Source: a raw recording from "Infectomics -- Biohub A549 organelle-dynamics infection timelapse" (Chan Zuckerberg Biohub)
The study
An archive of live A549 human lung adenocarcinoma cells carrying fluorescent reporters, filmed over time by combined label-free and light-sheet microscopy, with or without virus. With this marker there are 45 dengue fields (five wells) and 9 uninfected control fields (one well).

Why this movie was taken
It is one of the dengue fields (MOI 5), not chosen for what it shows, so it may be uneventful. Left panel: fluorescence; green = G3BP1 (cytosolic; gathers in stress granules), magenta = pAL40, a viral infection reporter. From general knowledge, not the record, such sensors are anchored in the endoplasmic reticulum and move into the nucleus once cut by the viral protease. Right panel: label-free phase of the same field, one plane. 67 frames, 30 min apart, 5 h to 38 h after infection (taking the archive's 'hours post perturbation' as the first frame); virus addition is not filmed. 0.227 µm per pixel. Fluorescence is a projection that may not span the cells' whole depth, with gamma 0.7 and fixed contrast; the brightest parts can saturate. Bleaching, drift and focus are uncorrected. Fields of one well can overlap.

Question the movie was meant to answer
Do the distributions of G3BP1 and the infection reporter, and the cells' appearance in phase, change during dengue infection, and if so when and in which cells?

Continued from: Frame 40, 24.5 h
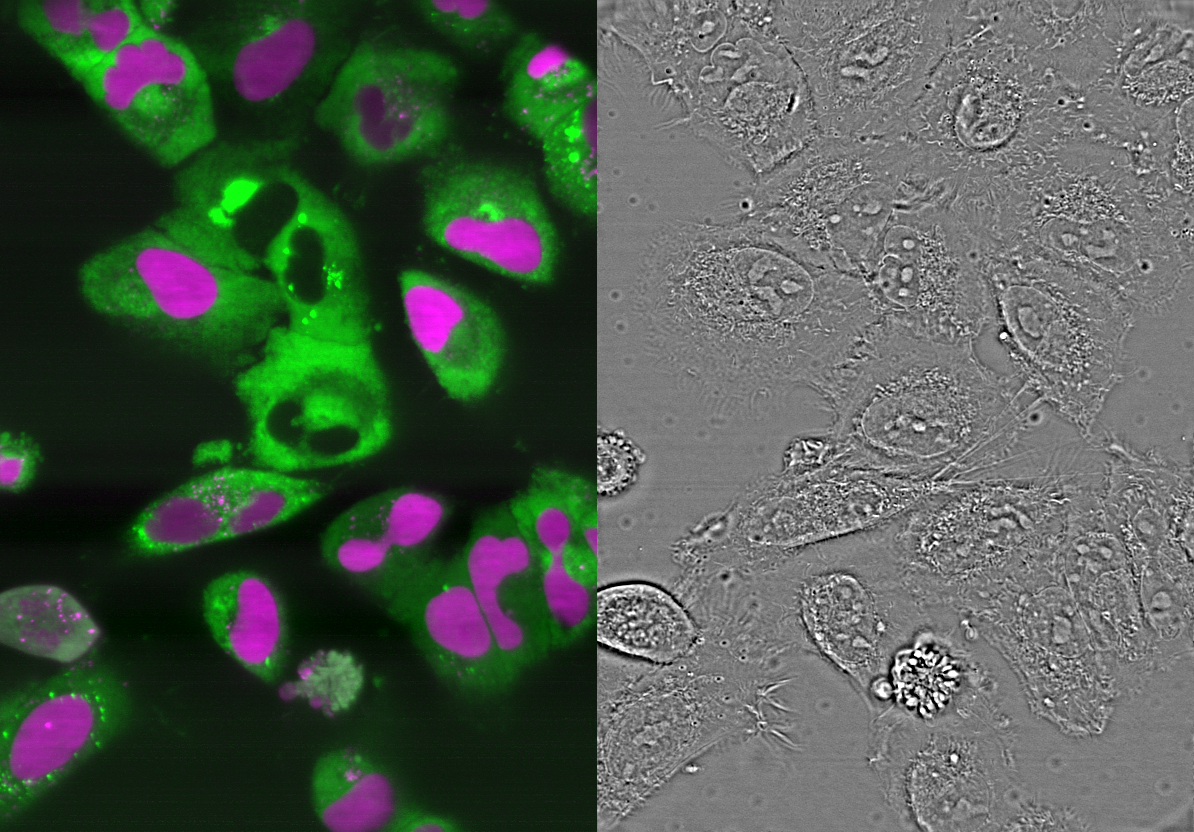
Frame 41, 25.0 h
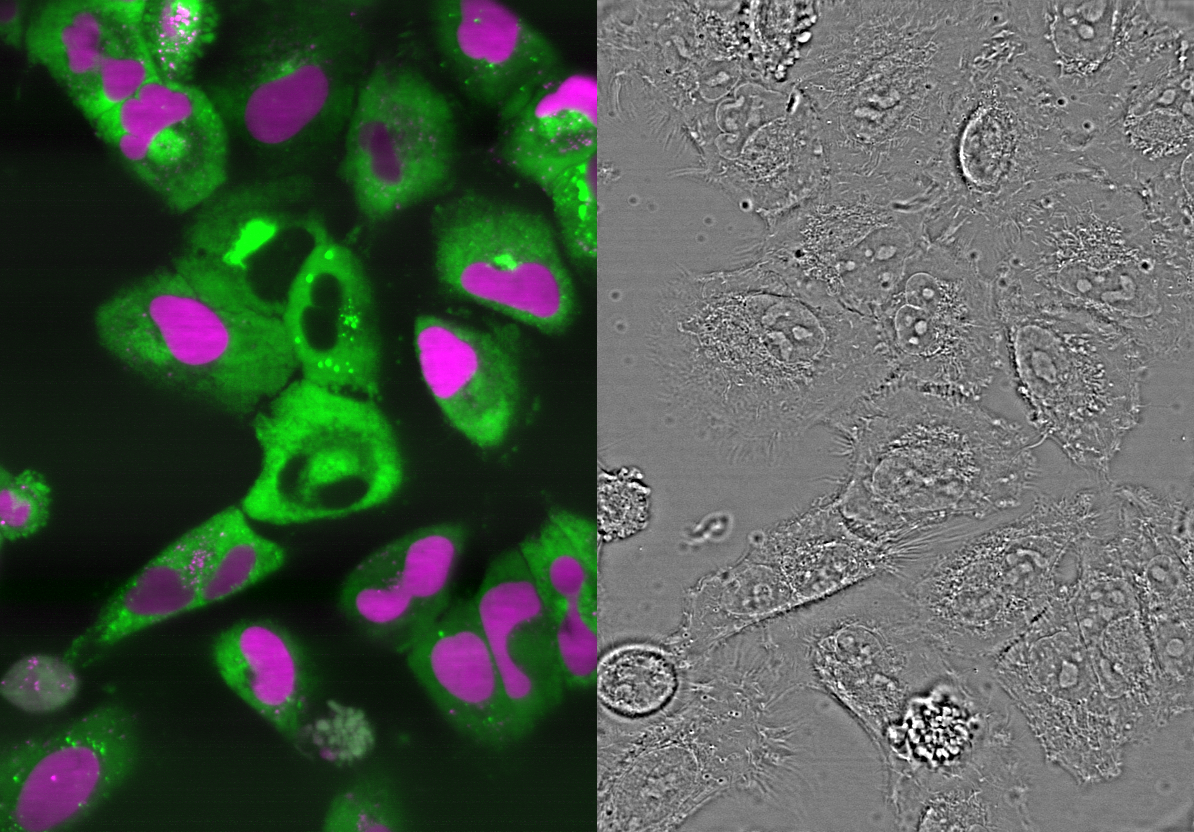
The cell that rounded at the side edge is still in mitosis. It has tightened into a smooth sphere with reporter spread throughout and no blebs, which further argues against death. Daughters have yet to appear.

The stress response persists in the reporter-poor pair, and the second cell's is growing: the few round G3BP1 bodies below its nucleus have become about five, alongside the perinuclear cluster. The first cell's mass is now elongated and irregular; it may be a pliable cluster moulded by the nucleus and cytoplasm. The G3BP1 spot in the notch of the nearby reporter-bright nucleus has persisted and looks denser, making a real granule more likely, while the adjacent reporter-bright cell stays diffuse. A G3BP1 mass is also forming against a lobed, reporter-bright nucleus in the upper corner group, where a rounded, blebbing cell with bright reporter has come into view, its fate unclear.

The blebbing lobe between the fused binucleate cell and its reporter-poor neighbour is gone. Both cells now extend toward that gap and the binucleate cell has regrown a tail, so the lobe was probably a protrusion that respread or was withdrawn.

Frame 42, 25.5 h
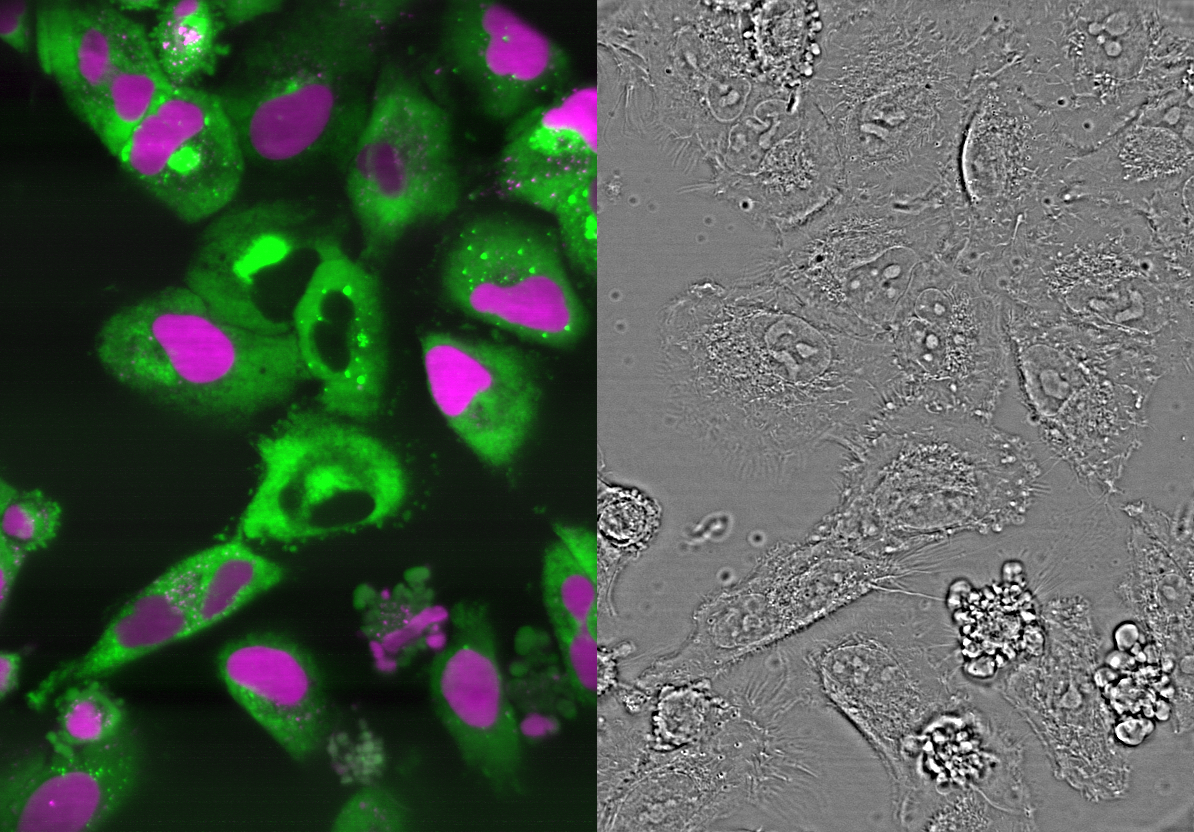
Death is now spreading among reporter-bright cells. Two of the three daughters of the tripolar division, flat at 25.0 h with dumbbell and C-shaped nuclei, collapse within 30 min into clusters of large G3BP1-containing blebs, and their reporter is packed into irregular, broken pieces. This fragmentation fits apoptosis better than the reversible blebbing seen earlier. The third daughter, whose nucleus is smoothly oval, stays flat between them. Death about 4 h after an abnormal mitosis, in the daughters with misshapen nuclei, makes chromosome imbalance a plausible cause alongside dengue. Neither showed a clear stress-granule field beforehand, so granules are not an obligatory prelude.

The rounded cell at the side edge has probably divided: two smaller bodies with compact, refilled nuclei flank its former position. The one in full view blebs, as earlier daughters did, but death is not excluded.

The persistent G3BP1 spot was the start of a stress response: that reporter-bright cell now carries many scattered foci, while the notch mass is gone. The G3BP1 mass in the upper corner group brightens. The lower reporter-poor cell is pulling in its margin, leaving G3BP1-containing beads, probably on retraction fibres.

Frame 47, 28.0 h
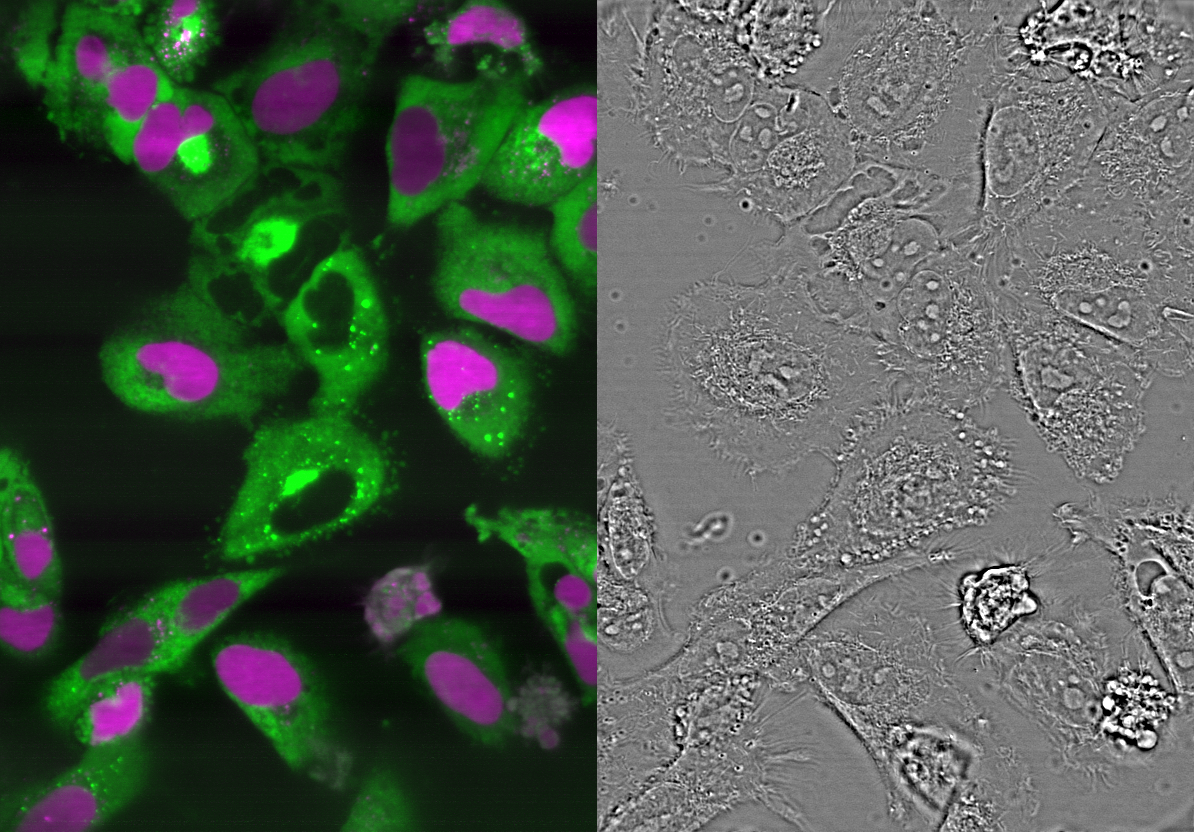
The stress response has now reached the third reporter-poor cell, the lowest of that cluster. Its G3BP1 first gathers beside the nucleus by 26.0 h, then condenses into many scattered foci between 27.0 and 27.5 h while the diffuse pool dims, as expected if cytosolic G3BP1 is recruited. A shared state or local signal now looks more plausible, but infection remains unreadable here. The first of the three develops marker-free gaps from 27.0 h, probably where its thinning cytoplasm has drawn back into strands.

Among reporter-bright cells, granules turn over faster: those that appeared by 25.5 h thin out and are essentially gone by 28.0 h, while the cell below gains its own from about 26.5 h. The side-edge cell with the dumbbell nucleus holds a large vacuole beside it at 27.0–28.0 h, clear in both channels.

Of the recently divided pair, the daughter in full view keeps an intact nucleus but stays compact and blebbing. The other blebbing cell above them elongates from 26.0 h and spreads, so it was not dying. The apoptotic bodies shrink and lose reporter. A reporter-bright cell in the opposite upper corner collapses between 27.5 and 28.0 h, losing most G3BP1 signal; death with membrane leakage is likely.

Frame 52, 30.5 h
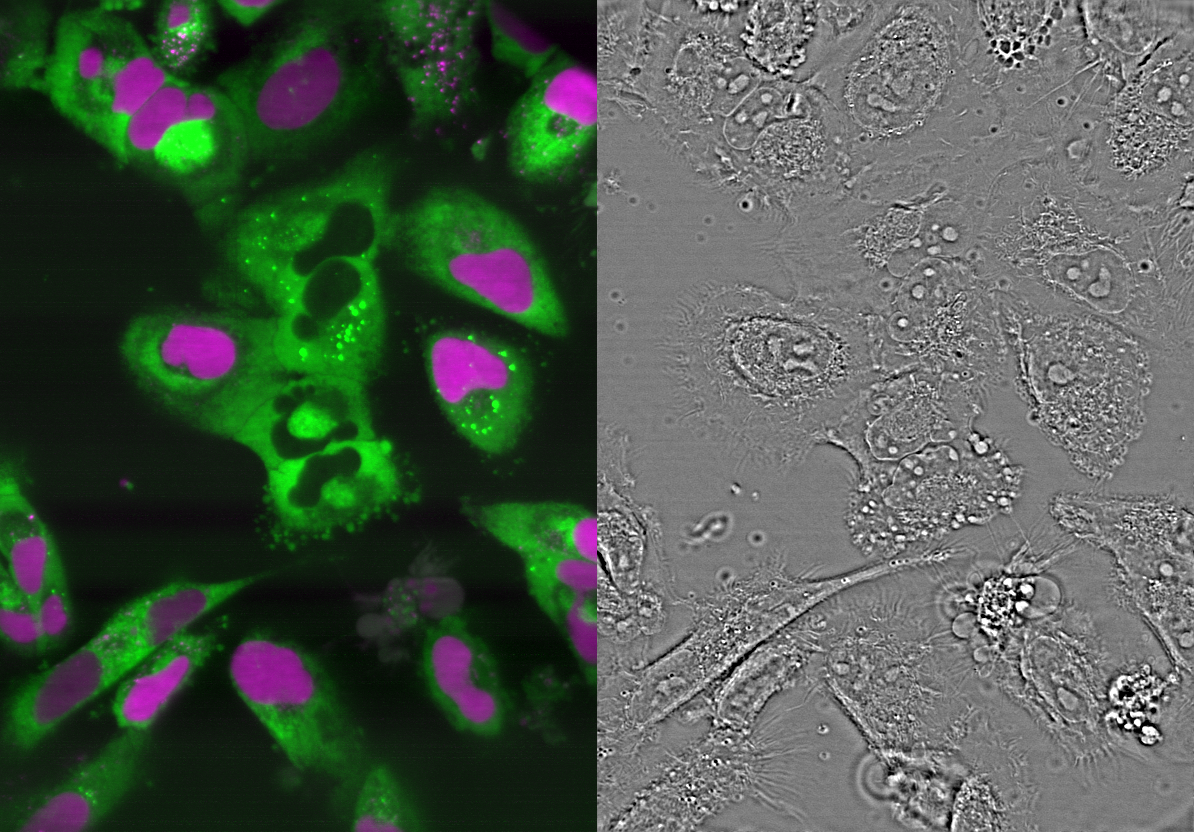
The lowest reporter-poor cell divides, and its stress granules dissolve as it enters mitosis. Its foci and perinuclear mass vanish between 28.0 and 28.5 h, when G3BP1 becomes almost uniform and no longer outlines a nucleus. Stress granules are known to disperse in mitosis, so this need not mean the stress ended. Two daughters stand there by 29.5 h, with G3BP1 excluded from their deeply lobed nuclei. By 30.5 h G3BP1 is dense in the nuclear hollows, either renewed condensation or just thick cytoplasm.

The uppermost of the three recovers without dividing: its large mass fades after 29.5 h into diffuse G3BP1 and small foci, consistent with disassembly, and its marker-free gaps fill as it respreads. The middle cell keeps its granules, as does the reporter-bright cell beside it.

The reporter-bright cell on the other side of the cluster vacuolates reversibly: a ring of small vacuoles surrounds its nucleus from 29.0 to 30.0 h and is gone by 30.5–31 h, with nucleus and nucleoli intact. The large vacuole in the side-edge cell has also closed. The G3BP1 mass in the upper corner group enlarges, and one apoptotic body swells into pale, balloon-like blebs by 30.5 h, suggesting secondary membrane rupture.

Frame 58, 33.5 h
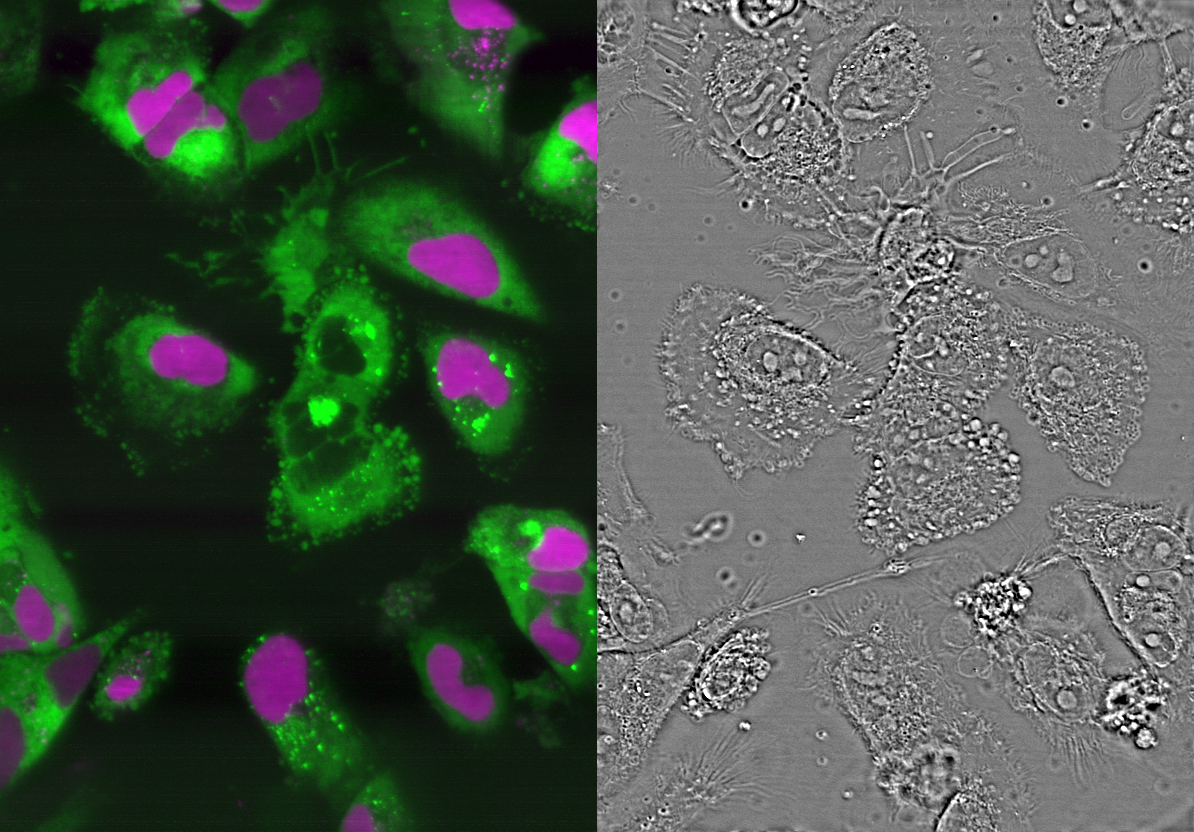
The reporter-poor cluster is pulling apart, and its uppermost cell has abruptly lost its spread shape. It stays flat with a clear nucleus through 32.0 h, then by 32.5 h retracts onto radiating fibres while its nuclear G3BP1 gap fades. Some foci remain at first rather than dissolving as in its dividing neighbour, and by 33.5 h it is irregular and dimmer rather than spherical. Death or failed adhesion now looks likelier than mitosis, but daughters could still appear.

Below, the upper recent daughter's perinuclear G3BP1 weakens by 31.0–31.5 h, forms a compact mass at 32.0 h, loosens at 32.5 h and is bright again by 33.5 h. That favours renewed condensation after mitosis, though such waxing and waning leaves focus or cytoplasmic thickness possible.

Stress recurs among reporter-bright cells: the lower central cell, whose earlier foci had cleared, carries many again by 33.5 h, and the side-edge cell builds perinuclear masses from about 32.5 h. The rounded, blebbing cell at the upper edge breaks apart by 31.0 h, a further death. The small side-edge daughter contracts again from 31.5 h and its nucleus shrinks; having blebbed since its birth without dying, it need not be apoptotic.

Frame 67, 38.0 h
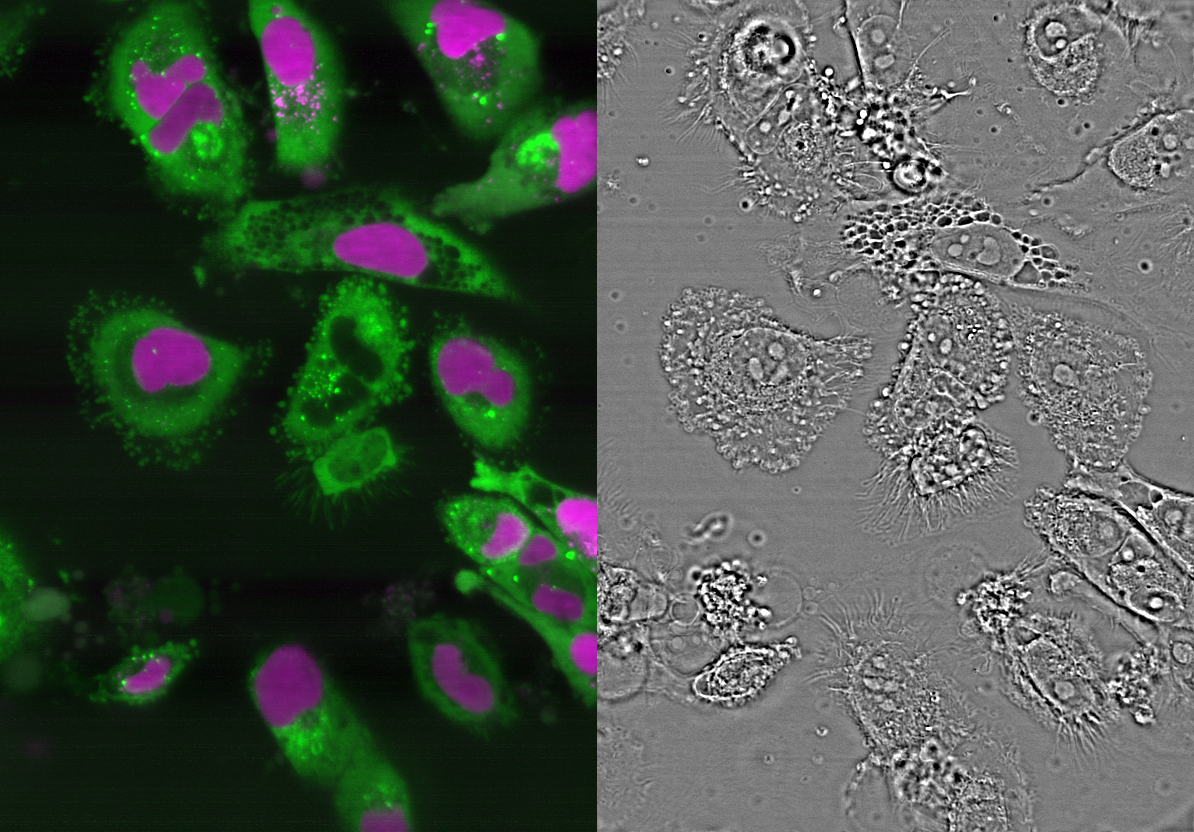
Death and vacuolation now dominate. The uppermost reporter-poor cell was dying, not dividing: after briefly widening at 34.0 h it is reduced by 35.0 h to faint G3BP1 balloons, as expected when membranes rupture and cytosol leaks. The fused binucleate cell, flat with both nuclei at 34.0 h, collapses by 34.5 h into a blebbed remnant. The first responder's reporter-bright neighbour follows by 35.5 h, and a side-edge cell ruptures into pale balloons by 36.5 h.

The reporter-bright neighbour of the dead reporter-poor cell, whose own granules had cleared by 28 h, extends into the gap, then vacuolates. Marker-free holes appear beside its nucleus by 36.5 h and honeycomb the cytoplasm by 38.0 h, matching phase, while nucleus and nucleoli stay intact. Swollen ER is a candidate, as in Zika-infected cells (PMC6971992), but endolysosomes are possible; dengue is a plausible but unproven cause.

In the upper recent daughter, the compact G3BP1 mass disperses after 34.0 h into small foci. Her sister shrinks abruptly onto retraction fibres by 38.0 h, either death or mitosis. The small cell thought possibly apoptotic repeatedly contracts and elongates with an intact nucleus, so it is still alive.

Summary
Dengue is known to replicate on ER membranes; its protease would release the reporter into nuclei, while stalled translation can gather G3BP1 into stress granules. At 5 h, G3BP1 was diffuse and reporter sat mainly in perinuclear puncta. Nuclear reporter rose unevenly, first clearly in one spindle-shaped cell at 8.5 h, near the 8 h reported for a similar sensor (PMC9640912). It was strong in many cells by 13 h and in most by 19.5 h, consistent with protease cleavage. Mitosis repeatedly dispersed this pool and daughters' nuclei refilled, so it behaves as soluble and importable.

Granules arose asynchronously. The first responder assembled them at 6.5 h and cleared them by 17.5 h; reporter-poor neighbours followed at 21.5–27.5 h, and several reporter-bright cells from 17 h, including the spindle-shaped cell and one with two episodes. In one cell they dissolved at mitotic entry (28–28.5 h).

Cells kept dividing, even when reporter-bright (24.5–25.5 h). Deaths began at 22.5 h, recurred at 25.5 h and continued late. Vacuoles came and went at 27–30 h, and one cell was heavily vacuolated by 38 h.

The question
Largely answered for this field. Nuclear reporter passes well above anything in three uninfected fields (one well), where nuclei stay dim to 38 h even though cells divide; two other dengue wells show the same rise. In sampled frames those uninfected fields also lack G3BP1-only granule fields, honeycomb vacuoles and collapsed remnants, all of which recur in the other dengue wells, so these changes accompany infection. G3BP1 condenses only in subsets: two reporter-dim or partly visible cells early (13.0 h), then reporter-poor and reporter-bright cells (25.0, 38.0 h). Granules therefore do not track nuclear reporter simply. The reporter-poor cells cannot be scored, the first responder's nucleus never clearly left the uninfected range while measured (to 28 h), and without viral staining the cause in any one cell is unproven.

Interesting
1. Abnormal divisions preceded death. Two daughters fused back into one cell (19.5–20 h), which died at 34–34.5 h; a binucleate cell divided three ways (20–21.5 h), and the two daughters with misshapen nuclei died together at 25–25.5 h while the third survived. Infection could impair mitosis, but uninfected A549 fields also hold binucleate and lobed-nucleus cells. The lineages are well supported, the cause is not. Test with membrane and chromatin markers, comparing error and death rates with uninfected wells.

2. Vacuolation was reversible in two reporter-bright cells (27–30 h) but honeycombed another at 36.5–38 h while its nucleus stayed intact, suggesting ER swelling, as in Zika infection (PMC6971992), or endolysosomal vacuolation. The origin is a guess. Test with ER and LAMP1 markers, dextran uptake and a dengue replication inhibitor.

3. Granules appeared one after another in three neighbouring reporter-poor cells, the first two sisters, while the first responder's lasted 11 h with a dim nucleus. This could reflect shared lineage, a paracrine signal or a separate stress. Test with lineage tracking, dsRNA and NS3 staining, phospho-eIF2α, PKR knockout and interferon-receptor blockade; cycloheximide should dissolve true stress granules.

